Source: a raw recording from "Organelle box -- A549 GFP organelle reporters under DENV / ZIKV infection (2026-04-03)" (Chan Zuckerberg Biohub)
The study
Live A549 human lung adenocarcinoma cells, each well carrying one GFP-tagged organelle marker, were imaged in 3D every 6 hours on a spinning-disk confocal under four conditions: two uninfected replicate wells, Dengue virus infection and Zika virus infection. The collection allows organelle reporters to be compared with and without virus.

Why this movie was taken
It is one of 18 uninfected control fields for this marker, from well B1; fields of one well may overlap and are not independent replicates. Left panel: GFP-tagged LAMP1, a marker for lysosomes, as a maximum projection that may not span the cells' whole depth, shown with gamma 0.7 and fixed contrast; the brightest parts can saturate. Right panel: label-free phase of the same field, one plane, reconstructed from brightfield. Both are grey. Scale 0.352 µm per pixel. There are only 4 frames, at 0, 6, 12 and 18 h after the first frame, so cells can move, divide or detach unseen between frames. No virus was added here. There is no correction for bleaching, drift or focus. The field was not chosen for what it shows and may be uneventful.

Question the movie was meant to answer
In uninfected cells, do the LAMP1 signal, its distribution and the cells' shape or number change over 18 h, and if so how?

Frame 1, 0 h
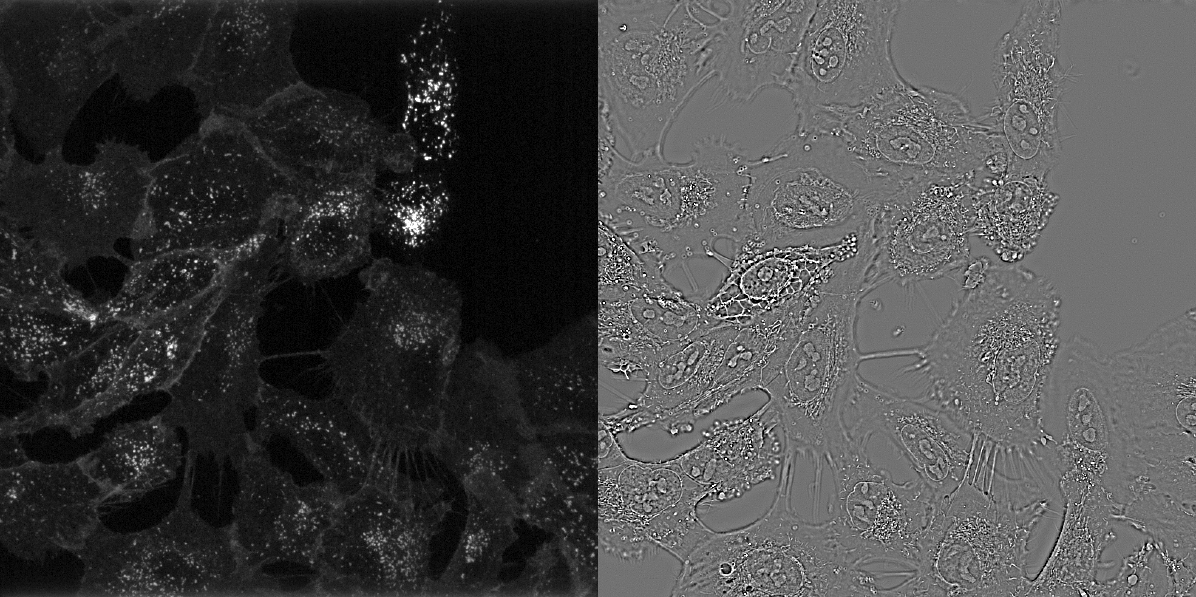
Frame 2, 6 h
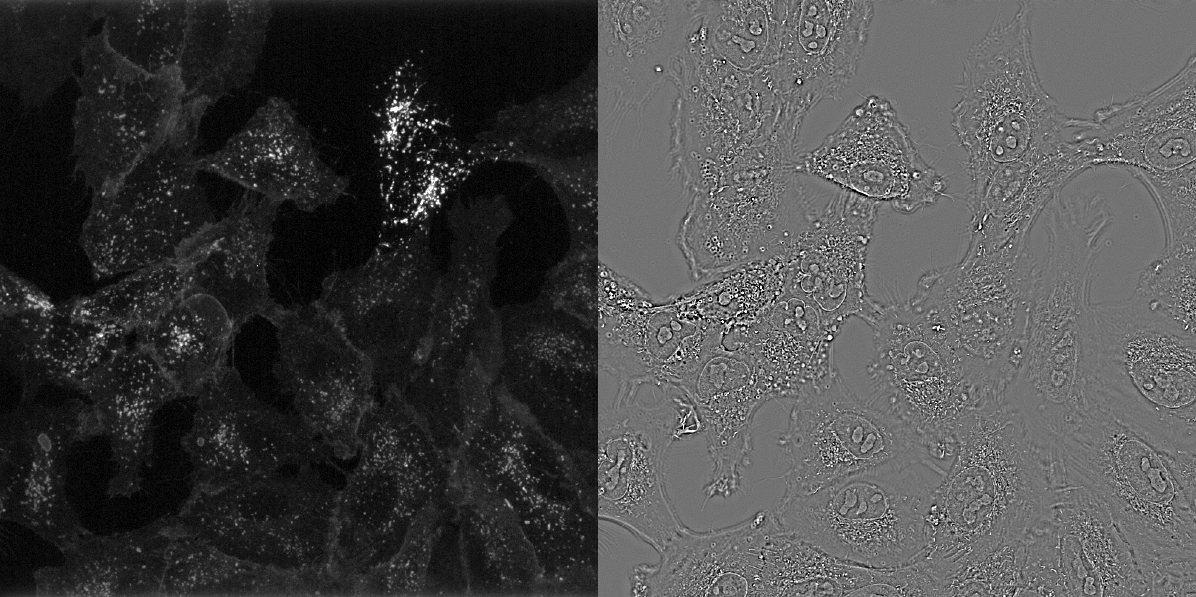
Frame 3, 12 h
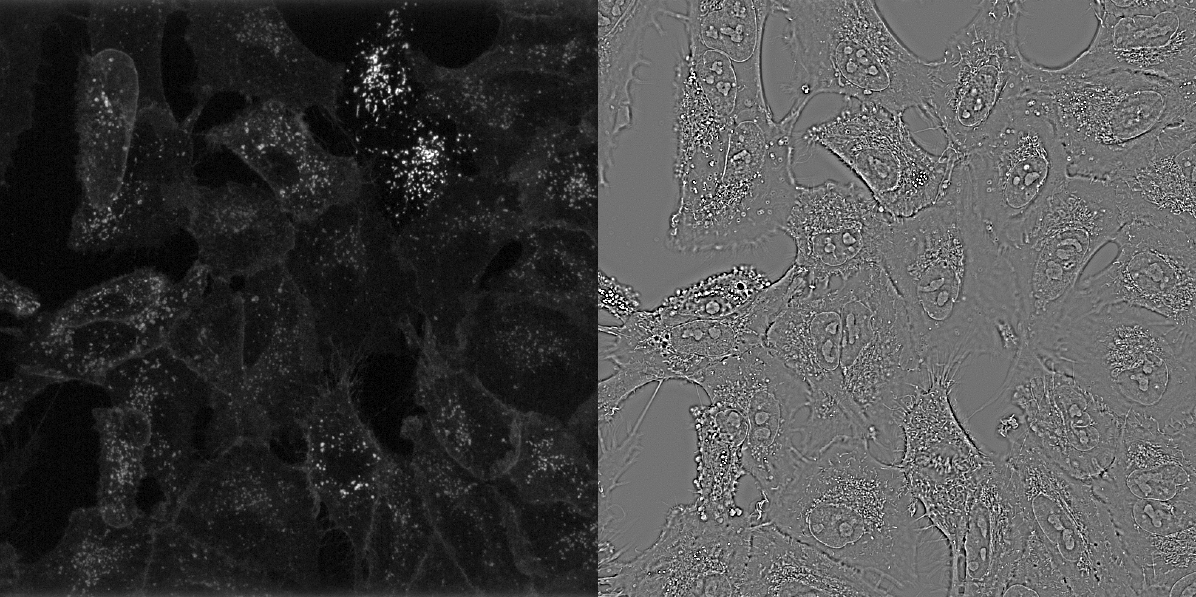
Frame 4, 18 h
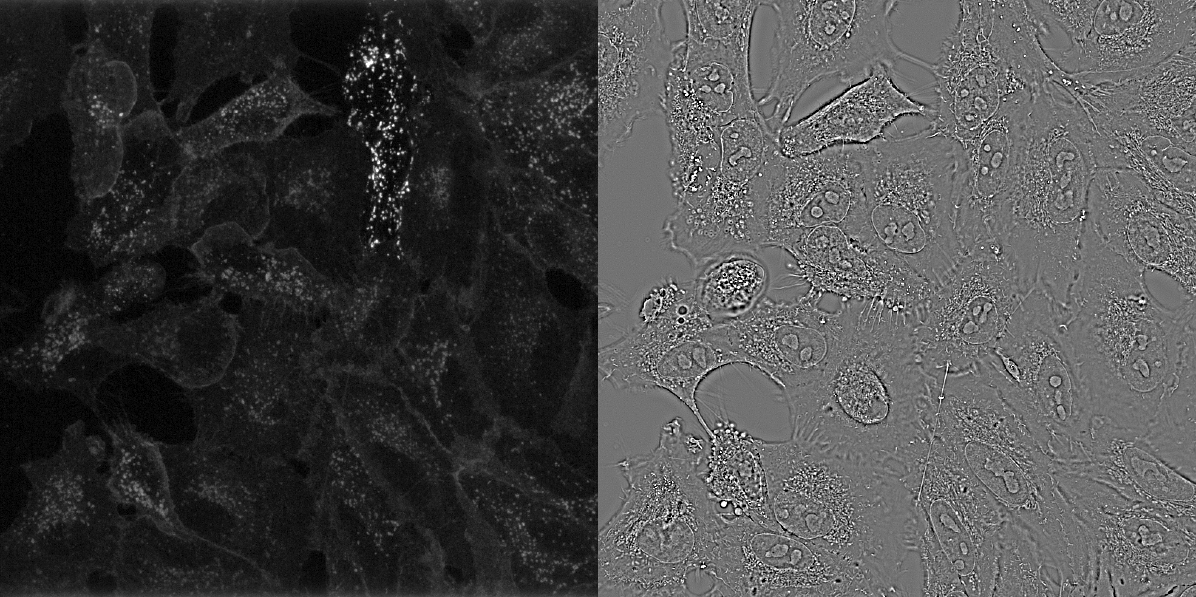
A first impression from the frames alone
Intense lysosome-like puncta in two cells that almost lack the surface and diffuse LAMP1 signal of their neighbours. Seen: in every frame these cells hold the brightest puncta in the field, yet their bodies are darker than adjoining cells. At 12 and 18 h, when enclosed, they look like dark territories filled with bright spots. Simple overexpression of a LAMP1 reporter would be expected to raise the surface and biosynthetic pools too. Inference: they may be cells with little or no reporter but strongly autofluorescent lysosomes (lipofuscin-like material), cells that retain nearly all LAMP1 in lysosomes, or cells with an unusual lysosomal load. The notes report similar cells in the other uninfected well, so the type recurs. It matters for the virus comparison because a few such cells could dominate a field-average LAMP1 intensity.

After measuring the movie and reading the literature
Rare cells with very bright lysosomes, dim surface
In a lung cancer cell line carrying a glowing lysosome marker, a few cells have very bright spots but much less of the faint overall glow seen in their neighbours; why is not known, and natural fluorescence has not been ruled out.

The tests that would decide the cause are missing: no reporter-free A549, spectra, GFP or surface LAMP1 staining, or z-stacks. What follows separates what is seen from what is guessed.

Seen. Most cells in this LAMP1-GFP line show modest spots over a smooth glow. Two cells in this field have spots about 2.3 times brighter than others (unsaturated spots, two frames) over a much darker lamella. Phase shows intact nuclei and spread lamellae, so they are cells and not holes. In 7 such cells from four fields, 12 of 12 lamella boxes are darker than all 8 neighbour boxes, though boxes were placed by hand in one frame per field and the medians nearly touch. The glow is reduced rather than always absent. The type appears in 4 of 5 other movies, one of them by eye only, and in 3 of 4 uninfected fields, so it does not need virus. It is not clear in uninf2_0. The window around the two main-movie cells holds 24-30% of punctum signal, so the warning about field averages stands.

Not settled. Whether these cells form a class is open: the spot scatter is continuous in ZIKV_0, and by eye some cells have only one of the two traits.

Guessed. I lean to reporter-positive cells holding LAMP1-GFP in lysosomes. In one DENV_5 cell two vesicles have GFP rims, as a membrane marker would, but that frame is dim and may be defocused. Median spot peak fades alike in both groups from 0 to 12 h (-20% and -19%), but total punctum signal over 18 h falls less in the bright window (-13% vs -37%), which would suit pigment, although it is confounded. Phase at spots is mixed: no excess absolute contrast, yet a higher signed value in the main movie. Autofluorescence therefore remains a serious rival, and such cells are reported in carcinomas. Inheritance rests on one field where one binucleate bright cell is followed by two; no division was seen.

Maximum projection favours spots over haze and may miss the upper membrane, so it could exaggerate the contrast. It treats neighbours alike, but cannot be excluded.

The nearest opened paper, PMC13102219, shows that ectopic expression alters LAMP1 localisation; PMC13193097 shows that surface and lysosomal LAMP1 can shift. What is left as new is only the description of this pattern in this line, most likely ordinary reporter heterogeneity. No report of the exact pattern appeared in a few searches.

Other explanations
1. Reporter-negative or low cells with autofluorescent lysosomes or vesicles (lipofuscin, riboflavin), about 30%. For: main-movie lamella near gap level; smaller total fading; positive signed phase at main-movie spots (5.59 vs 1.61); 488-excited autofluorescent cells are reported in carcinomas including non-small-cell lung cancer. Against: rims in one DENV_5 cell; no excess absolute phase contrast at bright-cell spots over shifted positions (13.8 vs 15.2+-1.4; 12.7 vs 11.5+-1.0; 16.8 vs 15.7+-1.1), but the test is weak as ordinary spots exceed it only slightly. 2. Mixed-in cell from another reporter line, about 10%: would fit a discrete look; LC3 is the only listed marker likely to be punctate. 3. Tail of a continuum of reporter level and sorting, about 10%: ZIKV_0 scatter is continuous and intermediate cells exist. 4. Projection or display effect, about 5%: the maximum projection favours spots over haze and may miss the upper membrane, so it could exaggerate the contrast. It acts on flat neighbours in the same frames too, but cannot be excluded without z-stacks. Averaging is not involved; saturation understates spots; the bright band at the top edge would raise haze, not lower it. Simple overexpression predicts more haze, opposite to 12 of 12 boxes.

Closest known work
Nearest: PMC13102219 (opened, passages): ectopic LAMP1/Rab11 expression gives an aberrant shared compartment absent at endogenous or knock-in level. Same: reporter level changes where LAMP1 sits. Differs: no rare bright-spot, low-haze cells in the passages read. PMC13193097 (opened, passages): newly made LAMP1 reaches lysosomes mainly through the plasma membrane; losing Arl8b recycles it to the surface. Same: surface and lysosomal pools can shift. Differs: HeLa knockdowns, in the opposite direction. PMC7920313 (opened, passages): 488-excited autofluorescent glioblastoma cells hold riboflavin through ABCG2, citing non-small-cell lung carcinoma. Same: rare green cells. Differs: no reporter line, not A549. PMC3025911 (not opened, abstract): ABCG2-rich extracellular vesicles. PMC4333225 (not opened, listing): autofluorescence and lipofuscin. Left as new: only the description of this pattern in this A549 line.

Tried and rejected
Spot scatter against local haze: dense spots and gap edges contaminate it, and its median haze at bright spots did not show the effect. Phase-texture haze map: 'dark cell' area was mostly gap borders, so not used. Nucleus boxes: spots overlie nuclei; values in bright cells 16-43 (20th percentile), not lower than neighbours' lamellae in every case, so not used. Phase contrast at spots: weak and mixed. Total signal over time: confounded. DENV_5 frame 2 is dim (cell haze median 16.5 vs 33-37 in its other frames). Folder other7 has no known identity and could not be viewed; its values were not used. No per-cell census, reporter-free control or raw z-stack test could be run.

